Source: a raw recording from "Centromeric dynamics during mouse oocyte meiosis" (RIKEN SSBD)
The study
Confocal time-lapses of mouse oocytes in meiosis, on SUMO, PIAS ligases, Sgo2 and PP2A at centromeres, and on centromeric cohesion.

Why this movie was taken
It is one of several recordings of individual oocytes expressing mEGFP-tagged PIAS proteins (PIAS1 to PIAS4), made to record their localization; this one expresses mEGFP-PIAS1. No other treatment is stated. Left panel: fluorescence, a maximum projection of 17 planes 1.5 µm apart; green is mEGFP-PIAS1, magenta is not named for this set and is probably H2B-mCherry (chromosomes). Right panel: transmitted light, middle plane only. 0.128 µm per pixel, field 33 µm. 220 frames, about 2.99 min apart, 0 to 655.8 min; the meiotic stage at the first frame is not recorded. Limits: 123 frames are missing and black, so events may fall in gaps; depth is lost in the projection; jumps of the whole field are probably microscope re-centring; contrast is fixed per channel for this movie alone, with smoothing and gamma 0.8, so a weak channel can show mostly background; bleaching is uncorrected. There is no separate centromere marker. The recording was not chosen for what it shows and may be uneventful.

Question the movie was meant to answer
Where is PIAS1 in the oocyte relative to the chromosomes, and does its distribution change over the recording?

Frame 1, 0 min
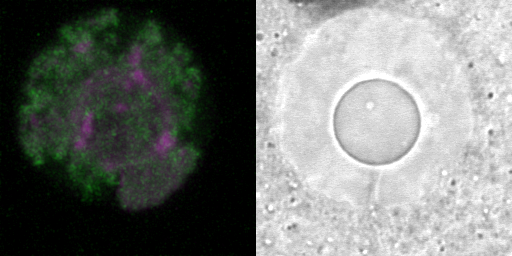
This oocyte is still in prophase I arrest, or just about to leave it, because its large nucleus, the germinal vesicle, is intact. Transmitted light shows a smooth nucleoplasm about 25 µm across around a single round nucleolus of about 11 µm, with granular cytoplasm outside. In mouse oocytes, a rise in CDK1 activity breaks down this nucleus; the bivalents then condense, attach to a spindle and segregate, while Sgo2-PP2A protects centromeric cohesin. PIAS1 is a SUMO E3 ligase, and the movie asks whether it stays with the chromosomes through these steps.

For now, mEGFP-PIAS1 is concentrated in the nucleus and nearly absent from the cytoplasm. Within the nucleus it largely follows the chromatin: pockets with almost no H2B signal hold only about a quarter of the PIAS1 signal found over chromatin. Much of it is therefore probably chromatin-associated rather than free. The probable H2B signal also marks a few denser clumps, some against the nucleolus with a faint rim around it, suggesting partial chromatin gathering there. PIAS1 is not further enriched on these clumps, and with no centromere marker, centromeric binding cannot be judged. Signal over the nucleolus may come from planes above or below it.

The nuclear margin is uneven, and one lobe has smoother, mixed signal bordered by a line in transmitted light. This is probably a fold of the envelope, which might precede breakdown but does not prove it.

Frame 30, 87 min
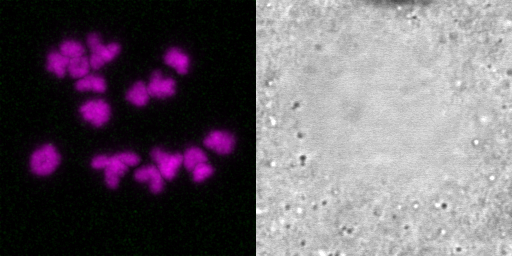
The oocyte has left prophase arrest and entered meiosis I. At 27 min the germinal vesicle was still a smooth disc with its nucleolus, although the chromatin inside was already gathering into lobes. By 36 min the nuclear margin had gone and only a round nucleolar remnant of about 2.5 µm was left, so breakdown fell between these times. The chromatin was then a tangled cluster, about 19 µm long at 42 min; by 87 min it has resolved into compact bodies, some lobed or cross-shaped as expected of bivalents. Fewer than the 20 bivalents of a mouse oocyte can be counted, because some overlap.

The bivalents have also spread outward to about 26 µm, around a chromosome-poor centre within a zone of granule-free cytoplasm. This fits early prometaphase, when, in other mouse oocytes, growing microtubules push chromosomes outward; no spindle is labelled here.

PIAS1 outlasted the nucleus on the chromosomes, but only briefly. At 36 min it still traced the condensing chromatin, far above the cytoplasm; by 42 min it had dropped to about half that, and from 54 min the bivalents are at background. Its late loss from chromatin suggests release rather than simple spilling from a broken nucleus. Released protein would be diluted roughly 30-fold in the oocyte and hard to see; degradation is also possible, and weak centromeric binding could be missed.

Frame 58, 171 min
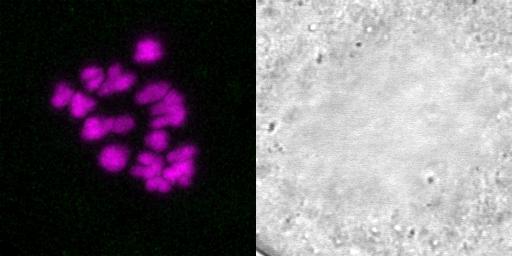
The oocyte is still in prometaphase I, but its bivalents have been drawn back together, probably by the assembling spindle. They were spread across about 27 µm at 102 min, then closed in gradually to about 24 µm by 135 min and about 21-22 µm by 156 min. Bivalents also became individually distinct as they did so. A steady retreat over nearly an hour suggests many attachments being pulled in over time rather than one abrupt collapse. From 156 to 171 min most bivalents only shift and turn slightly.

Many now lie around a chromosome-poor centre. This could be the prometaphase belt known from other mouse oocytes, in which bivalents ring the outside of the young spindle before stable kinetochore attachment. Without labelled microtubules, and with depth projected, this remains a guess. They have not aligned into a plate, and no homologues have visibly separated. The granule-free cytoplasm still extends well beyond them.

PIAS1 stays near background, with no convincing enrichment on the bivalents or around them. It has not detectably returned to chromosomes as they congress, although weak centromeric binding could still be missed.

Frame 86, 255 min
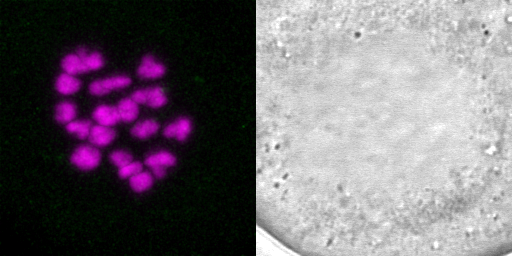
The oocyte is still in meiosis I before anaphase, and its bivalents are rearranging without drawing much closer together. Their overall spread stays near 18-20 µm, but by 186 min several already lay across the once chromosome-poor centre. At 204-219 min most bivalents formed a crowded, bent band; by 234-240 min this had opened into a rounder, more evenly spaced field. By 255 min many bivalents stand apart as compact or lobed bodies. This weakens the earlier belt interpretation, since the open centre did not last.

Microtubule attachments are probably being made and corrected, which would reposition and turn individual bivalents. The change from band to round field could also come from the whole young spindle turning, so that the same array is seen from another side. The round field could be a loose metaphase plate viewed along the spindle axis, or bivalents at different depths flattened by projection; neither can be chosen without a labelled spindle. No paired chromosome sets have moved apart, so homologue separation is not evident.

PIAS1 remains near background. A faint spot beside one bivalent at 255 min resembles weak patches away from the chromosomes, so it is not convincing evidence of binding.

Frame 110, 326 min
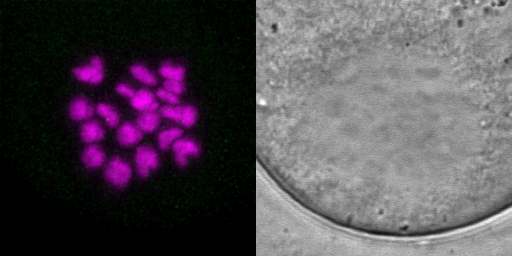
The oocyte remains in meiosis I before anaphase, but its bivalents are now moving less relative to one another. Neighbours still rearranged between 255 and 278 min; afterwards many keep recognisable places, such as the three-lobed bivalent on the field's edge and the round one beside it. By 326 min about 19 bodies can be told apart, close to the expected 20, in a round field still about 17 µm across. This limited overlap favours a loose metaphase plate seen along the spindle axis, with bipolar attachments probably restraining the bivalents. No doubling of bodies indicates homologue separation.

The group also lies closer to the oocyte cortex, with the gap narrowing from roughly 9 to 6 µm between 290 and 326 min. This could be early actin-driven spindle migration, but rotation of the oocyte or a shifted focal plane could mimic it.

PIAS1 stays near background; tiny specks on bivalents do not persist and also occur elsewhere.

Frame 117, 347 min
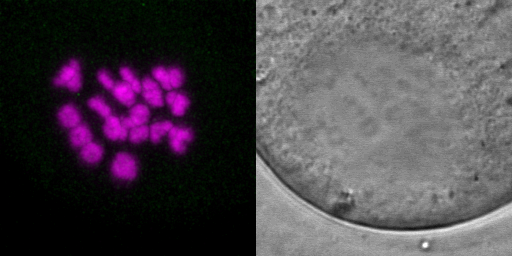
The oocyte is still in meiosis I before anaphase, but its bivalents have turned partly as a group, mostly between 335 and 347 min. Those nearest the cortex swung around the field by roughly 25-30°, while those on the far side turned less than 10°. Shared movement suggests the bivalents are held in a common spindle, which may be turning or tilting; rolling of the oocyte could contribute, though it would not explain the uneven turning.

Individual positions also changed. A two-lobed bivalent beside the large round one apparently moved inward, leaving the round one alone at the edge. Attachments are therefore probably still being adjusted, and the calming described at 326 min was not lasting. The field remains about 17-18 µm across, with no sign of homologue separation.

The gap to the cortex stays near 6 µm, giving no further support for spindle migration. PIAS1 remains near background; one tiny speck lies between bivalents, not on them.

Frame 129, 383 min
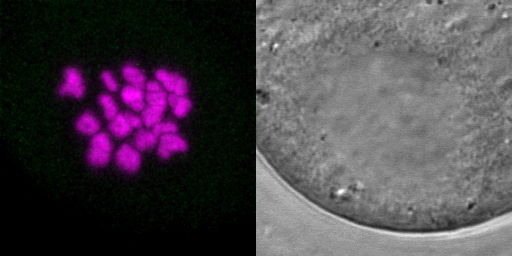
The oocyte is still in meiosis I before anaphase, and its bivalents are being rocked and repositioned within what is probably a common spindle. By 365 min the side of the field away from the cortex had swung about 20° from its 347 min orientation, while the cortical side turned less. This had largely reversed by 383 min, so the turning noted at 347 min looks more like spindle rocking than a sustained rotation.

Neighbours also rearranged. One bivalent left the row of three at the field's edge by 365 min to lie beside the large round one, then sat against the middle member by 383 min. Attachments are probably still being adjusted under opposing pulls. The field has narrowed slightly toward the cortex, from about 16 to 15 µm. A two-lobed body opposite looked split at 371 min but joined again by 383 min, so this was not homologue separation.

PIAS1 stays near background, with no lasting enrichment on bivalents.

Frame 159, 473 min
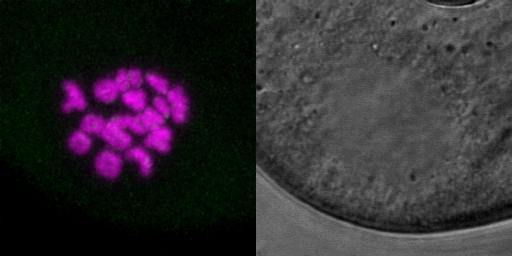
PIAS1 is returning to the chromosomes while the oocyte is still in meiosis I before anaphase, more than seven hours after nuclear breakdown. Until about 419 min the bivalents carried no more mEGFP-PIAS1 than the surrounding cytoplasm. Faint foci stand out on them from about 431-437 min, are clear by 449 min, and keep brightening to 473 min, when roughly 40 can be picked out over the chromosomes. With 20 bivalents, that is close to two per bivalent, as expected if each homologue gains one site, probably at or near its centromere; no centromere is marked. Diffuse cytoplasmic signal rises far less, by about a quarter since 383 min. Recruitment therefore appears selective, though slowly accumulating protein could be passing a detection limit.

The bivalents meanwhile exchange neighbours gradually, without separating homologues; the three-lobed bivalent at the edge and the large round one remain recognisable. A narrow chromosome-poor cleft now separates an outer arc from a middle row, but the bodies have not doubled and the field remains about 16-17 µm across. Microtubule pulls are probably still repositioning bivalents.

The granule-free zone narrows only slightly, from roughly 19 to 17 µm, so organelles may be closing around the spindle, although a shifted focal plane could mimic this. The gap to the cortex stays near 6 µm.

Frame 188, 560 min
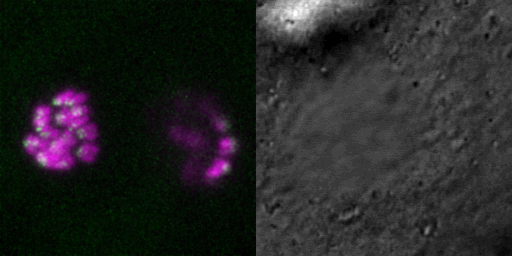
The oocyte has undergone anaphase I, carrying PIAS1 on its chromosomes. At 536 min the bivalents still form one field about 16 µm across; by 542 min homologues are parting. The centres of the two sets are about 12 µm apart at 548 min, 14 µm at 554 min and 18-19 µm at 560 min. Separase cleavage of arm cohesin probably released them. One set is then compact, about 10 µm across; much of the other is dim, probably lying partly beyond the imaged depth. The cell margin is briefly distorted beside the spindle at 542 min, but no furrow or polar body can be identified.

The sets part largely in the image plane. By 512-536 min many bivalents were already stretched within that plane, so the spindle had probably turned or tilted before the split, if it was ever seen end-on.

mEGFP-PIAS1 foci brightened steadily before the split, from 473 to 536 min, with several at opposite ends of elongated bivalents. At 548-554 min both sets carry about 16-21 foci of similar brightness, concentrated on the side facing away from the partner set. Mouse centromeres lie near chromosome ends and lead toward the poles, so this pattern supports recruitment to centromeres or adjacent pericentromeres, although neither is marked. The cytoplasm rises little, so increased binding is more likely than expression alone.

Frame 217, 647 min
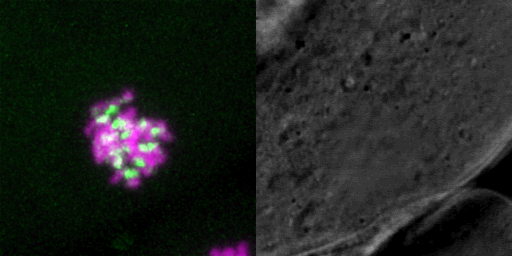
The oocyte has probably finished meiosis I and entered meiosis II, keeping one chromosome set. The partner set comes partly into view at the field edge from about 620 min, inside a rounded body separated from the oocyte by its margin in transmitted light, most likely the first polar body. Its extrusion was not recorded. The sliver of its chromatin in view shows no bright PIAS1 foci.

The retained chromosomes stay clumped at 575-605 min, form a bar about 10 by 5 µm from 617 to 638 min, then appear by 647 min as a looser 10-13 µm group with protruding arms. The bar is as long as the clump is wide, so a flattened disc may have turned edge-on and then face-on again. It could be a compacted telophase mass or an early metaphase II plate. No nucleus is seen to re-form.

mEGFP-PIAS1 on the retained set strengthens continuously. Its total signal above cytoplasm is about half again higher by 602 min than at 578 min, and about threefold by 647 min, without a matching cytoplasmic rise; the brightest foci reach the display limit from 617 min, and overlap in the bar exaggerates local brightness. Many foci lie inward of the arm tips, some paired, supporting recruitment around centromeres, though these remain unmarked. Continued expression could contribute. A faint PIAS1 patch away from chromosomes, visible from 602 min on the polar body's side, might be a midbody remnant or autofluorescence.

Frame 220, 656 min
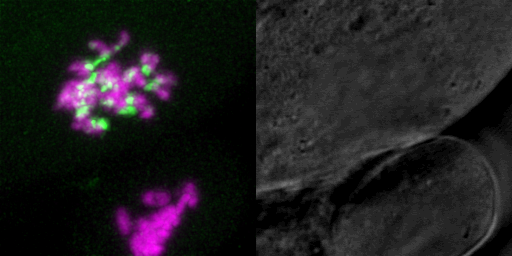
The oocyte's retained chromosomes are spreading into what is probably prometaphase II. Their field widens from about 12-13 to 15-16 µm, mostly between 650 and 656 min, as gaps open between individual chromosomes. Microtubules of a forming spindle could drive this, though turning of the set could exaggerate it. A stable metaphase II plate had therefore probably not formed earlier.

Several chromosomes now show splayed arms with mEGFP-PIAS1 near their junction, as expected if sisters have lost arm cohesion but remain joined at centromeres. One PIAS1 signal is drawn into a streak, perhaps stretched pericentromeric chromatin.

The first polar body is now clearly visible. Its chromosomes show strong chromatin signal but no PIAS1 foci, only the same level as the polar body's own cytoplasm. Foci were present on the partner set during anaphase, so PIAS1 has probably left these chromosomes. Diffuse PIAS1 in the polar body is somewhat below that of the oocyte but not absent, so supply alone may not explain the loss. The faint PIAS1 patch keeps its place beside the polar body, near the oocyte margin, consistent with a midbody remnant but also with autofluorescence. The recording ends with no metaphase II plate.

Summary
In meiosis I, the mouse oocyte separates homologous chromosomes; protected centromeric cohesin keeps sister chromatids together for meiosis II. This oocyte began with an intact germinal vesicle, with mEGFP-PIAS1 in the nucleus, largely following the chromatin. Nuclear breakdown fell between 27 and 36 min. PIAS1 still coated the condensing chromatin at 36 min, halved by 42 min and was at background by 54 min. Condensed bivalents spread to about 26 µm by 87 min, then drew gradually together through 156 min. For roughly the next six hours they shifted, rocked and exchanged neighbours, as expected while microtubule attachments are made and corrected, although no spindle was labelled. From about 431-449 min PIAS1 foci appeared on the bivalents, close to two per bivalent by 473 min, and brightened steadily. Homologues began to separate between 536 and 542 min, with foci concentrated toward the poles in both sets. One set entered the first polar body, whose extrusion was not recorded. The retained chromosomes stayed condensed, with no nucleus visibly re-forming, and by 656 min were spreading with splayed arms, probably in prometaphase II. Their PIAS1 signal kept rising, about threefold between 578 and 647 min.

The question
The movie answers most of it. PIAS1 changes distribution in three steps. Up to 42 min it is on chromatin broadly, without extra enrichment on dense clumps. From 54 to about 419 min it shows no enrichment on chromosomes. From about 437 min it returns as discrete foci, more than an hour and a half before anaphase I, and these are strongest at 647-656 min, many near the junction of splayed arms. Two foci per bivalent and their poleward placement in anaphase support centromeric or pericentromeric recruitment, but without a centromere marker the exact site is unproven. In another mEGFP-PIAS1 oocyte of this set, a metaphase I plate seen from the side carries the foci at its pole-facing tips, which strengthens this reading. Cytoplasmic signal rises slowly over the recording, so accumulating protein may contribute, and weak earlier binding may have been missed.

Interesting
First, PIAS1 foci were similar in number and brightness on both chromosome sets at 548-554 min, yet the polar body's chromosomes lacked them at 656 min, and the sliver visible from 626 min already did. Polar-body chromosomes therefore probably lose PIAS1. I am fairly confident, because another oocyte of this set also shows polar-body chromosomes without foci, and in a third their foci fade. Photobleaching each compartment separately and following recovery, alongside a centromere marker, would test retention and supply.

Second, PIAS1 left chromatin within about 20 minutes of nuclear breakdown and returned late in meiosis I. Cell-cycle regulation is possible, but accumulating protein could mimic the return. In sister recordings, foci became clear only around or after anaphase in two oocytes, and built up without any anaphase in a third, so recruitment is not strictly tied to homologue separation. The still higher level in meiosis II resembles Sgo2, which also reaches higher levels in pericentromeric chromatin then (PMC8629431). Confidence is moderate. Injecting mRNA at different times, blocking translation after expression, and staining endogenous PIAS1 would help separate these.

Third, one PIAS1 signal at 656 min formed a streak along or between chromosomes. It may be pericentromeric chromatin stretched by spindle pulling, or neighbouring foci merged by projection. Confidence is low. Faster imaging with centromere and microtubule markers, then acute nocodazole, should show whether the streak shortens when tension is removed.

